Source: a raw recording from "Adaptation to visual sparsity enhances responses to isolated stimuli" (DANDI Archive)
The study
The authors image genetically targeted neurons of the motion-vision pathways in living, head-fixed Drosophila while the fly views light and dark patterns, and ask whether and how these neurons adapt to stimulus sparsity, that is, whether contrast changes are rare and isolated or dense.

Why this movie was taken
It is one of many recordings, covering several cell types (here T4/T5; others include L1, L3 and Tm1), made to compare responses across the ON (brightening) and OFF (darkening) pathways. A SPARC-labelled subset of direction-selective T4/T5 neurons expresses GCaMP6f (brighter = more calcium; R59E08 SPARC-D-GC6f, R42F06, nSyb-PhiC31). Female, 2-7 days old; one two-photon plane of the optic lobe. Top: fluorescence, background subtracted. Bottom: difference from each pixel's clip median (grey none, white brighter, black dimmer). First minute of 17 min, 0 to 59.69 s, 195 frames, each averaging 4 raw frames at a stated 13 frames/s (the file also gives a conflicting 3). Stimulus identity and times are not recorded; scale unknown; orientation may be rotated or mirrored. Speckle is photon noise; paired black and white edges may be tissue motion; faint stripes may be stray stimulus light. Bleaching is uncorrected. The clip was not chosen for its content and may be uneventful.

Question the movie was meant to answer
Does calcium in the labelled T4/T5 neurons change during visual stimulation, and if so where, when and in which direction?

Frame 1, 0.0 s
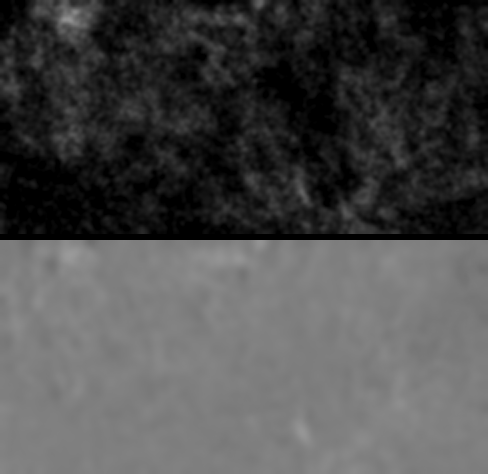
T4 and T5 neurons are the first direction-selective cells of the fly's motion pathway. From other work, T4 dendrites in medulla layer 10 handle brightening edges and T5 dendrites in lobula layer 1 handle darkening ones. Both send axons to the four lobula plate layers, each layer serving one of four motion directions (PMC5582866). A dendrite integrates excitatory and inhibitory inputs from neighbouring columns with different delays, so it depolarises most when an edge moves its preferred way; voltage-gated channels then admit calcium, which GCaMP6f reports. The experiment probes whether these responses depend on how sparse or dense contrast changes are.

The labelled arbors are now mostly near their clip-median calcium, since the difference panel is almost uniformly grey. Their faint, mottled fluorescence fits fine neurites from a SPARC subset at low resting calcium. A dark gap separates two stretches of labelled tissue, perhaps two neuropils or layers, but I cannot assign them or tell T4 from T5. A short, thin neurite beside the gap and a resting-bright patch at the plane's edge on one flank sit modestly above their medians, so they may hold extra calcium. A single frame cannot separate activity from slight movement or not-yet-bleached baseline, nor show any link to a stimulus.

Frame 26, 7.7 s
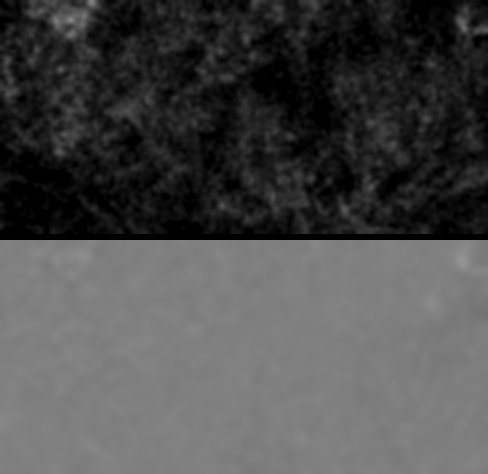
A few labelled T4/T5 neurites probably had a calcium transient while most of the arbor stayed at rest. By 1.2 s a compact, curved process at the far corner of the plane brightened sharply, together with fainter spots nearby and one beside the bright edge patch. All stayed raised to about 3.7 s, then faded unevenly, leaving only a weak excess now. Gradual fading in place, without paired dark edges, favours calcium being pumped out over a tissue shift, although a focus change could have contributed to the onset.

GCaMP6f usually decays within a second, so seconds-long fading suggests waning synaptic drive or slow calcium clearance, if the stated frame rate is right. Such local, sparse activity would suit neurons with small receptive fields meeting their preferred motion, but no stimulus record confirms this.

The thin neurite by the gap appeared displaced at 1.2 s and was lost by 2.5 s, so its early excess may partly reflect movement.

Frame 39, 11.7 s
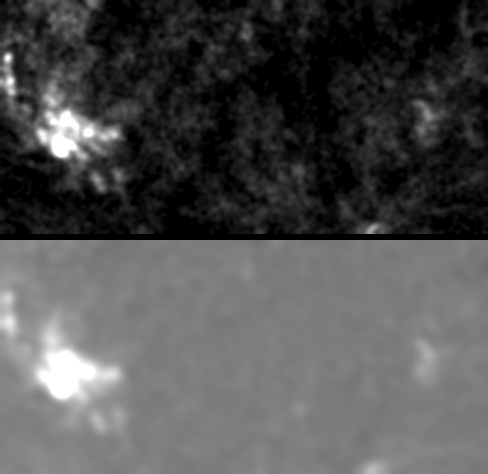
Calcium rises in separate groups of labelled T4/T5 neurites, one after another. By 9.8 s a hooked process, a patch at the plane's edge, a long thin neurite and a small spot lit up on one side of the dark gap or near it. On the opposite flank, paired fine neurites brightened through 10.5 s, then a process at the edge by 11.1 s. By 11.7 s a beaded, branched cluster there had gone from rest to the strongest signal so far, while the first group was mostly fading.

The surrounding resting arbor kept its pattern and no paired dark edges appeared, so calcium entry explains this better than tissue movement. The cluster's beads may be swellings on an axon terminal, but a dendritic arbor is also possible.

Because neighbouring columns view neighbouring points in space, a moving edge could recruit neurons in sequence. Neurons with different preferred directions responding to separate stimuli would also fit.

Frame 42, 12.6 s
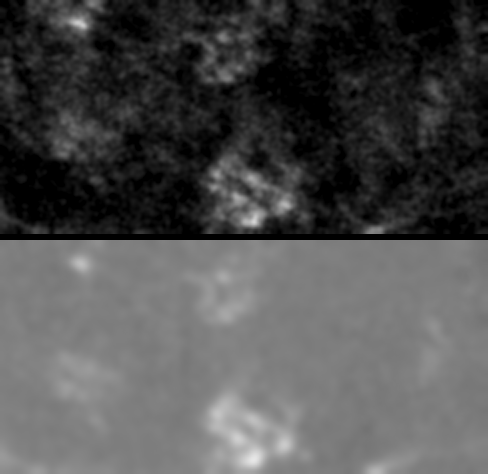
The active T4/T5 neurites hand over to another group: calcium clears from the flank cluster while it enters arbors nearer the dark gap. The cluster lost much of its signal by 12.0 s and is now only slightly above its median, with the beaded process beside it also back near rest. This sub-second fall suits GCaMP6f after drive has stopped, unlike the slow fading earlier, and fits the stated 13 frames/s better than 3.

By 12.3 s a slender beaded process and a separate, weaker mottled patch had risen together, along with a small distant spot. By 12.6 s activity beside the beaded process had broadened into a lattice reaching toward the gap, while the process's upper end had dimmed. Neighbouring neurites were therefore probably recruited in turn, without paired dark edges to suggest tissue motion.

A moving edge crossing the retinotopic map could produce this order, and the paired patches might be two layers serving the same visual region. Independent local stimuli remain possible.

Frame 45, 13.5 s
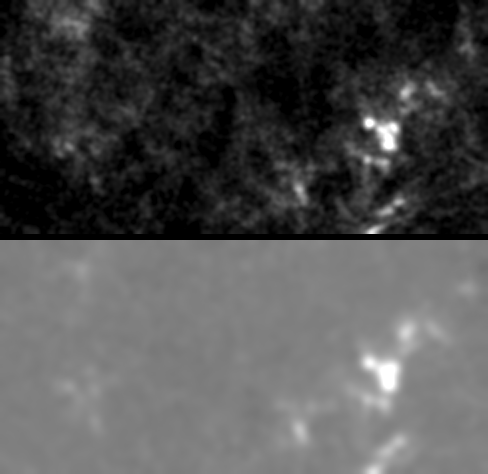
Calcium activity keeps moving through the T4/T5 population, now reaching neurites on the far side of the dark gap. By 12.9 s the lattice had faded while compact spots lit up along its gap-facing side and at the gap itself. These were weak by 13.2 s, and by 13.5 s a cluster of rounded swellings beyond the gap had gone from near rest to very strong signal, with fainter branches around it. The separate mottled patch and the distant spot meanwhile faded.

The spots suggest that at least part of the gap holds labelled but quiet neurites, so it need not be a neuropil or layer border, as first suggested.

The consistent order, with each group lit for only a few tenths of a second, strengthens the case for an edge crossing a retinotopic map, although stimuli flashed at separate places could still mimic it. The swellings are probably axonal boutons, where calcium would drive transmitter release. A thin beaded neurite near the plane's edge brightens along more of its length, perhaps partly because focus shifted slightly.

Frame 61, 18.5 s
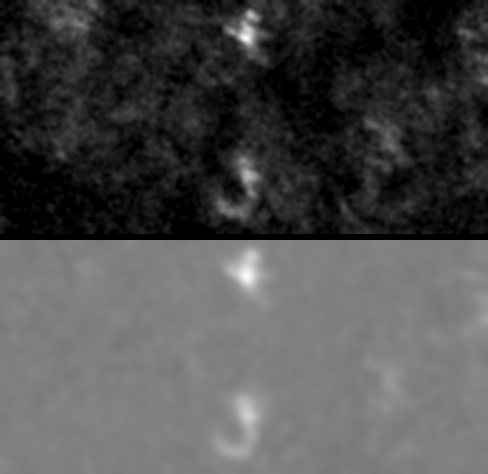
The sweep of calcium reaches the far edge of the plane and dies out, then a fresh response begins back on the near side of the gap. By 14.5 s the bouton-like cluster was still strong, its connected lower branch and nearby thin neurites had filled in, and spots beyond it at the plane's edge had lit. These edge spots held most of their signal at 15.1 s, while the cluster was already dimming.

The cluster faded over about two seconds and still keeps a faint excess, so my claim that each group is lit for only tenths of a second does not hold here. Lingering drive, or larger calcium loads clearing slowly, could explain this.

By 16.9 s a hooked process and a separate compact patch had risen weakly together; both are now strong. Their shared timing suggests a common stimulus, perhaps reaching two layers or two cells. Their return after the sweep fits a new stimulus, possibly an edge of different direction or polarity, better than the same edge continuing.

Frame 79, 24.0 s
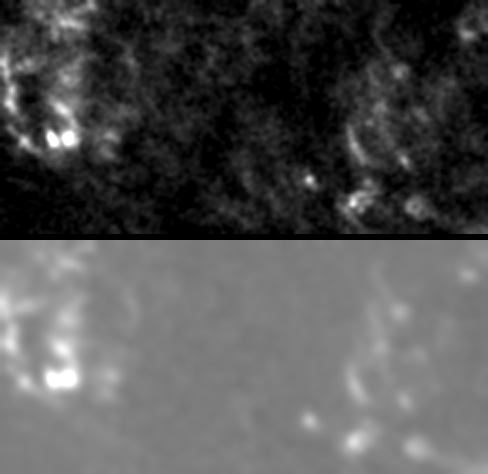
The slow response on the near side ends, then calcium enters two other groups of T4/T5 neurites in turn. The hooked process and the compact patch rise and fall together: both peak at about 20 s, the patch with the larger gain, and both are nearly at rest by 23.1 s. This parallel course suggests a shared drive, and their seconds-long elevation suggests sustained input or slow clearance more than a briefly passing edge.

By 22.2 s a rounded swelling beyond the gap is lit, and by 22.5 s a slender neurite and scattered spots join it. That group stays active while the opposite flank goes from rest to the strongest signal at 24.0 s, along beaded branches and two swellings. No paired dark edges appear, so activity explains this better than movement.

This order, far side first and then the flank, resembles the one at 9.8 to 11.7 s, about 12 to 13 s earlier, although different far-side neurites are lit now. A recurring stimulus could drive it, perhaps a returning moving edge, but one recurrence could be coincidence.

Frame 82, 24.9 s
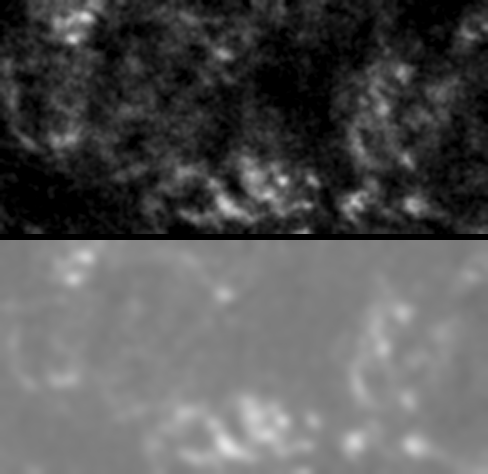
Calcium repeats the earlier sweep's route through the T4/T5 neurites, with some new participants. It leaves the flank cluster, and its two swellings dim to a weak excess by 24.9 s. A beaded process and short neurites beside it go from rest to active by 24.3 s, a looped lattice fills in toward the gap by 24.6 s, and compact spots on the lattice's gap-facing side light by 24.9 s as its trailing part fades.

The flank and the lattice took over in this order from 11.7 to 12.9 s, about 12.3 s earlier, at a similar pace and with partly the same neurites. Coincidence is now unlikely, and a periodically repeated stimulus is the better explanation. The matching direction favours an edge travelling the same way again, rather than the returning edge I suggested. The stretch between flank and lattice, silent in the first pass, is now active, so the second edge may differ, for instance in polarity, or different cells may have become responsive.

The slender neurite and swellings beyond the gap stay lit throughout, with only modest changes. They are probably driven separately from the sweep, perhaps by cells of another preferred direction or polarity, or they clear calcium slowly.

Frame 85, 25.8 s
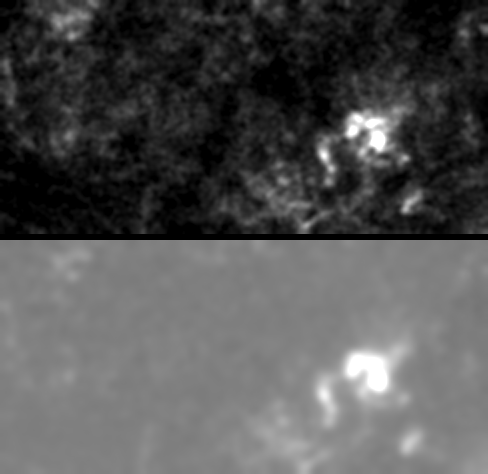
The replayed sweep crosses the dark gap into neurites on its far side. Calcium first surges in the dense cluster of compact spots on the gap-facing side of the lattice, peaking at 25.2 s, then falls sharply by 25.5 s as a short curved process at the gap and an arched process beyond it light together. By 25.8 s the arch has become a cluster of intensely active swellings, while the process at the gap holds its signal and the earlier groups are nearly at rest.

A bouton-like cluster beyond the gap also became very strong at 13.5 s, again 12.3 s earlier, so the match now extends across the gap. This strengthens the case for a periodic stimulus moving the same way over a retinotopic map, though a repeated sequence of local flashes would do the same.

The slender neurite beyond the gap, lit since 23.1 s, loses its excess by 25.5 s, just as this cluster starts. Its drive probably ended independently; active suppression by the arriving motion is possible but untested here.

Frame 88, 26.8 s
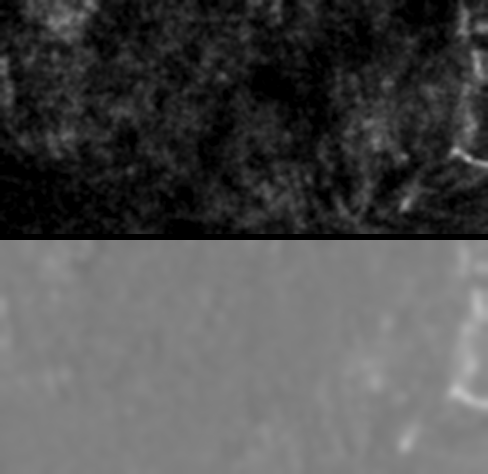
The sweep leaves the bouton-like cluster and reaches T4/T5 neurites at the far edge of the plane. The process at the gap loses most of its signal by 26.2 s, while the cluster fades stepwise to a weak excess by 26.8 s. Calcium is probably being cleared there after synaptic drive stops. A patch at the far edge brightens by 26.2 s, followed by a thin curved neurite at 26.5 s and a longer, slender process beside it by 26.8 s.

Spots at this edge also lit at 14.5 s, 12.3 s earlier, so the timing of the replay extends this far, but the cells mostly do not: slender processes are lit now, and the bright corner swellings of the first pass do not surge again. The cluster also peaked lower and cleared faster this time. The two passes may therefore have carried edges of different polarity, recruiting different cells; weaker drive or adaptation is also possible, and two passes cannot separate these.

An isolated swelling beyond the gap outlasts the cluster, then looks narrower as other fine neurites sharpen. A slight focus shift may therefore contribute to the edge neurites' appearance and the last part of the cluster's decline.

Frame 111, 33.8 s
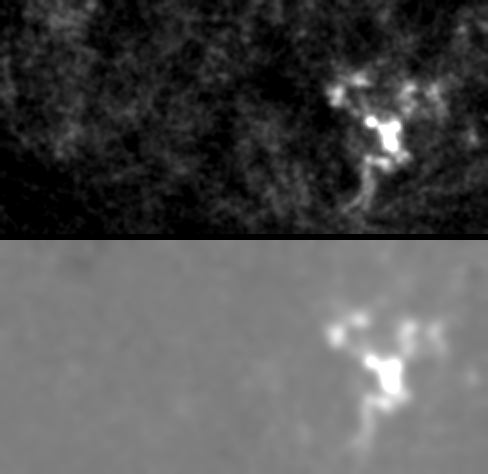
The T4/T5 arbors go quiet, then respond again in the opposite spatial order. Calcium drains from the far-edge neurites, leaving a hooked corner process and a few spots at 28.0 s, and nearly all labelled tissue is at its median by 31.4 s. By 32.6 s swellings at the far corner are strongly active. By 33.8 s they are back near rest while a branched, bouton-like cluster nearer the gap is intensely active, its slender stalk included. The connected stalk and swellings suggest an axon terminal, though a dendrite is possible.

An edge now moving the other way would explain this order, but two sites make a weak case. The cluster matches the one lit at 13.5 s in place and fine shape, so probably the same neurites respond in both orders. They may be tuned across the sweep axis, or may belong to overlapping cells, or may be answering local flashes.

The cluster does not fire at the 12.3 s period of the earlier sweeps, but an edge entering from the opposite side would reach each site at a different delay, so this need not break a regular stimulus cycle. The slow near-side response due around 29 to 33 s does not appear. Successive stimuli therefore probably differ, although adaptation could contribute.

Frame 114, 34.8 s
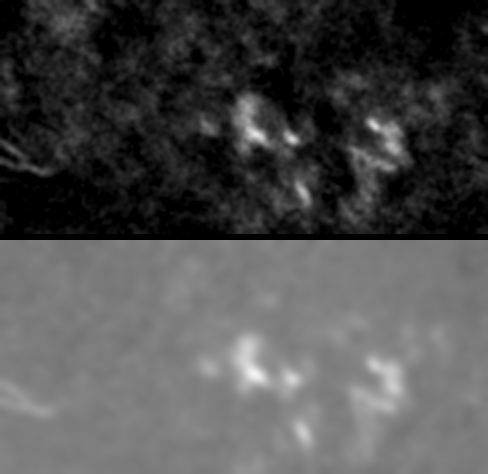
Calcium now passes from the bouton-like cluster toward and across the dark gap, the reverse of the two earlier sweeps. The cluster's core is already fading by 34.2 s while its gap-facing swellings brighten, and a compact spot and a slender process nearer the gap go from rest to active. The spot stays strong through 34.5 s; by 34.8 s a hooked patch farther along is clearly active, with a weak spot beyond it, and the gap-facing swellings are nearly at rest. Together with the far-corner response at 32.6 s, this makes four successive steps and strengthens the case for an edge moving the opposite way, though sequential flashes could still mimic it.

Two thin neurites on the distant flank break the order, appearing faintly by 34.5 s and clearly by 34.8 s. They match the pair that brightened there at 10.2 to 10.8 s, just before the first forward sweep, so a recurring calcium response of separately driven cells fits better than a chance focus shift. The cluster core falls to about a third of its peak by 34.8 s, as expected once its brief drive has waned, while the compact spot is now dimming too.

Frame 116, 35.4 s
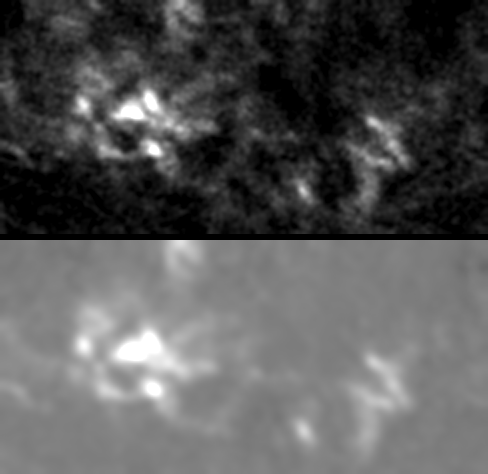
The reversed sweep crosses into the near-side T4/T5 arbor and recruits many neurites at once. As the hooked patch loses most of its calcium by 35.1 s, a beaded process and a broad, branched lattice beyond it go from rest to strongly active. By 35.4 s the lattice's gap-facing branches have faded, while intense swellings and a separate spot light closer to the flank. This continued order strengthens the case for an edge moving opposite to the first two sweeps.

The reversed sweep does not reuse the forward route here. Between the flank and the gap it runs in a parallel band beside the one the forward sweeps followed, sharing only about a seventh of the active area, against 60% between the two forward sweeps. In other work T4/T5 axons of opposite preferred direction end in adjacent lobula plate layers (PMC5582866), so these bands are probably two such layers, though no layer marker confirms it. A mottled patch away from this arbor rises in parallel, as one did at 12.3 s, but it lies at a different place along the sweep axis, so another layer or neuropil may hold its own map.

Beyond the gap, the compact spot is gone, but the bouton-like cluster and its stalk have stopped fading and begin to brighten slightly. Fresh calcium entry there, outside the sweep, explains this better than slow clearance.

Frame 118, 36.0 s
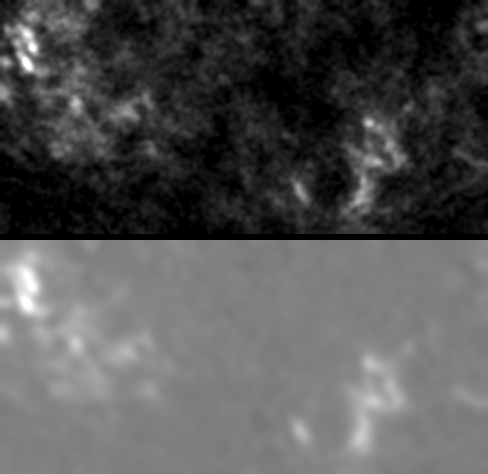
The reversed sweep runs out at the near-side flank, where the earlier sweeps began. The intense swellings lose much of their calcium by 35.7 s, while the separate spot nearer the flank strengthens and a beaded branch beyond it fills in. By 36.0 s the swellings and spot hold only a weak excess, and the beaded processes at the outer corner are the most active. From the far corner at 32.6 s, this crossing took about 3.4 s, similar to the earlier sweeps. One edge moving back over the retinotopic map at similar speed is therefore the simplest account, though ordered flashes remain possible.

The mottled patch is near rest by 35.7 s, so its cells were driven only briefly. In contrast, the bouton-like cluster beyond the gap stays lit more than 2 s after its onset. Its core sits at roughly a third of its first peak, while its stalk keeps gaining calcium and by 36.0 s exceeds its level during the sweep itself. Renewed synaptic drive explains a second rise better than a large calcium load clearing slowly; slight focus changes may sharpen the stalk but would not lift it steadily. A faint neurite appearing at the far edge does not fit the sweep.

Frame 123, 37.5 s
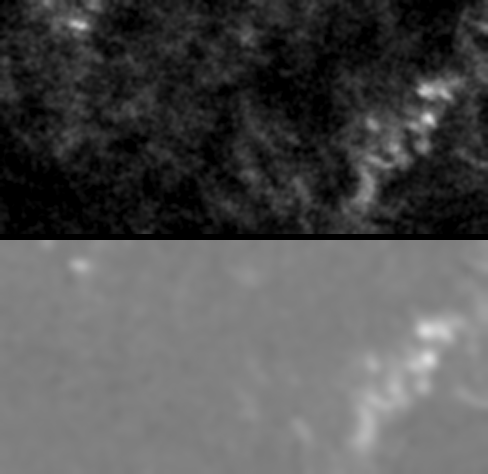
The reversed sweep ends at the near-side flank, while T4/T5 neurites on the far side of the gap carry on a separate response. The outer-corner processes lose most of their calcium by 36.3 s and are nearly at rest by 36.6 s, a fast clearance like that seen after earlier brief drive. A compact spot on that flank then rises by 36.6 s and stays raised.

The bouton-like cluster's core holds a low plateau, about a third of its peak at 33.8 s, while its stalk tops out at about 36.6 s and then slips back a little. A plateau needs calcium entry to balance removal, so the cluster is still being driven. The cluster's dimming at 37.5 s may be partly blur.

Beside it, toward the far edge, a chain of swellings appears faintly by 36.9 s and is strong by 37.5 s. This outward spread could mark motion in another direction, or a separately tuned cell. At the same time the hooked neurite beside the gap and the compact patch, the slow pair of 16.9 to 22 s, rise together very weakly from about 36.3 s. With the opposite flank's spot also active, one edge does not easily explain all of these sites.

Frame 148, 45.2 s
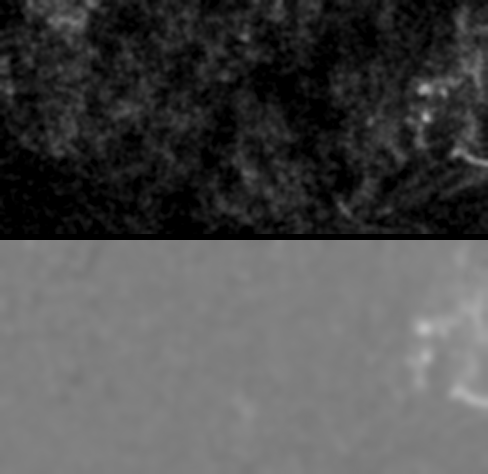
The far-side response switches off over about 3 s, weak activity persists near the gap, then the far side responds again. The bouton-like cluster's core is nearly at rest by 38.8 s while the outer chain of swellings stays strong; the chain is weak by 40.0 s and at its median by 41.2 s. At 45.2 s the chain is active again, without the core, which supports its being a separately driven cell or branch. A thin curved neurite and finer processes at the far edge join it.

Between these responses, the hooked neurite beside the gap and the separate patch stay weakly raised until about 44.6 s, having begun to rise near 36.3 s, and both are near rest by 45.2 s. Their shape matches the slow pair seen around 18 to 21 s, so the same neurites have probably answered again, at less than half their earlier strength. They rose after the first forward and the first reversed sweep, but not after the second forward one. An alternating stimulus fits that pattern, while adaptation could explain the weaker return.

The far-edge activity comes about 12.6 s after the reversed sweep began there, so a second reversed sweep may be starting, although the lit neurites are not clearly the same.

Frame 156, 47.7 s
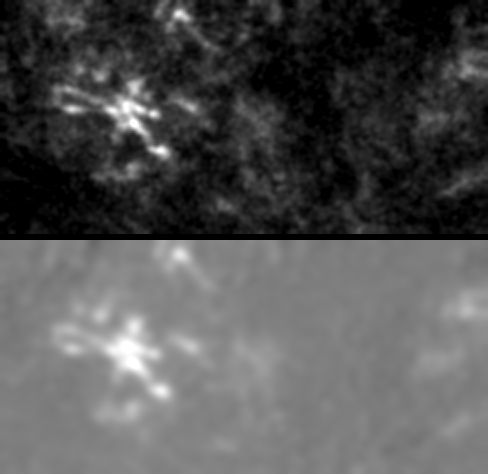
A second reversed sweep is now confirmed: calcium crosses the T4/T5 population from the far edge, over the gap and into the near-side arbor. The far-edge chain intensifies through 45.5 s, then scattered swellings nearer the gap light by 46.2 s. A compact patch there follows at 46.5 s, and by 46.8 s a dense cluster on the gap's near side is strongest. Short near-side neurites are active at 47.4 s and by 47.7 s form an intensely active branched arbor, as the cluster fades to a faint excess.

The first reversed sweep lit near-side swellings at 35.4 s, 12.3 s earlier, in the same band beside the forward route, so this direction probably repeats with the period of the first two sweeps. The replay is not exact: the bouton-like cluster that dominated the first reversed sweep stays almost silent now, and the far-edge chain takes its place. An edge of the other polarity, recruiting T5 instead of T4 or the reverse, would do this; adaptation of the cluster is also possible.

Connected branches rising together suggest that one neuron, or a few overlapping ones, depolarised throughout the arbor. The chain stays raised for over 2 s while the gap-side patch dims quickly, so decay again differs between sites, although focus varies.

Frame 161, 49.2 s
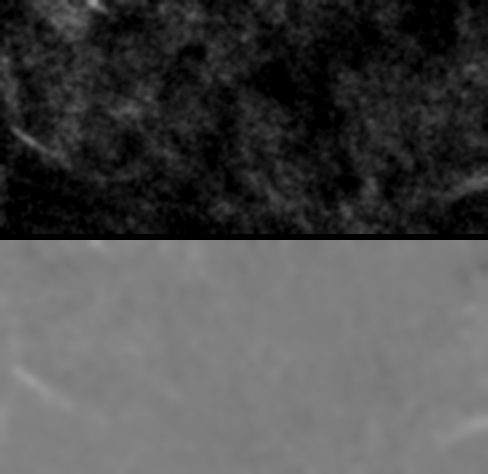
The second reversed sweep ends in the near-side arbor, and nearly all the labelled T4/T5 neurites return to rest. Calcium falls first in the gap-facing branches, while the flankward branch tips stay strong at 48.0 s. The whole arbor is weak by 48.3 s and almost at its median by 48.6 s. This staggered shutdown follows the sweep's direction, so calcium entry probably stopped slightly later toward the flank. Clearance in under a second fits GCaMP6f once drive ends, without the plateau seen in the far-side cluster at 36 to 37 s.

The far-edge swellings also fade by about 48.6 s, though a slender neurite there stays weakly raised. On the near-side flank, a thin, straight neurite appears faintly by 48.6 s and strengthens slightly by 49.2 s. It may carry calcium, but a focus shift could have exposed it.

The outer-corner processes most active at 36.0 s show no comparable strong response 12.3 s later, so the replay is incomplete; adaptation or a changed focal plane could explain that.

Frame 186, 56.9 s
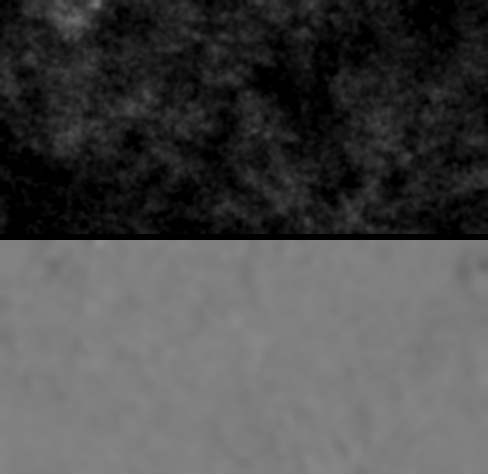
The labelled T4/T5 population settles to rest, except for one far-edge neurite that takes seconds to shut down. Its calcium climbs to a peak around 50.5 s, falls stepwise through 54.5 s and is close to its median by 55.7 s. That is much slower than the near-side arbor's clearance, so waning synaptic drive or slow calcium removal is likely. A neurite in the same place rose more weakly and briefly at 27.4 to 28.6 s, after the second forward sweep. Faint parallel neurites sharpen beside it with little excess, so a small focus shift may shape part of this.

The thin flank neurite loses its excess by 50.5 s, consistent with a brief transient, though focus drift remains possible.

The slow pair near the gap, seen around 18 to 22 s and weakly from 36.3 to 44.6 s, does not return. It was also absent after the second forward sweep at about 27 to 32 s. It therefore follows the first sweep in each direction and not the second, which fits two alternating stimuli, perhaps of opposite polarity, better than steady adaptation. The nearly uniform quiet now shows that these cells have little ongoing activity between responses.

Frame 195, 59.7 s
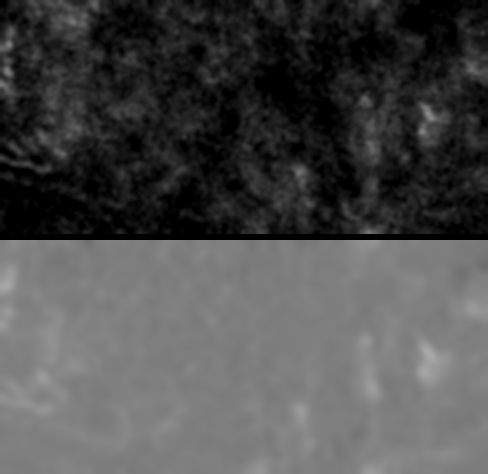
T4/T5 neurites on the far side of the gap leave rest and respond in turn, followed by the opposite flank. A patch at the far edge begins rising by 57.8 s and is strong by 58.5 s. A slender beaded neurite nearer the gap surges by 58.8 s, then a branched, hooked process and a gap-side spot strengthen. By 59.7 s the edge patch has largely cleared its calcium and the slender neurite is waning, while the hooked process is still strong.

Fine paired neurites on the near-side flank rise weakly from 58.8 s, and an edge process there is active by 59.7 s. Because the flank lights while the arbor between stays quiet, a third reversed sweep is unlikely. These are the same neurites that lit at 9.8 to 11.1 s, just before the first forward sweep, about 49 s or four 12.3 s periods earlier. The stimulus sequence is therefore probably restarting after a full cycle of two forward and two reversed sweeps, but the clip ends before any sweep could confirm this.

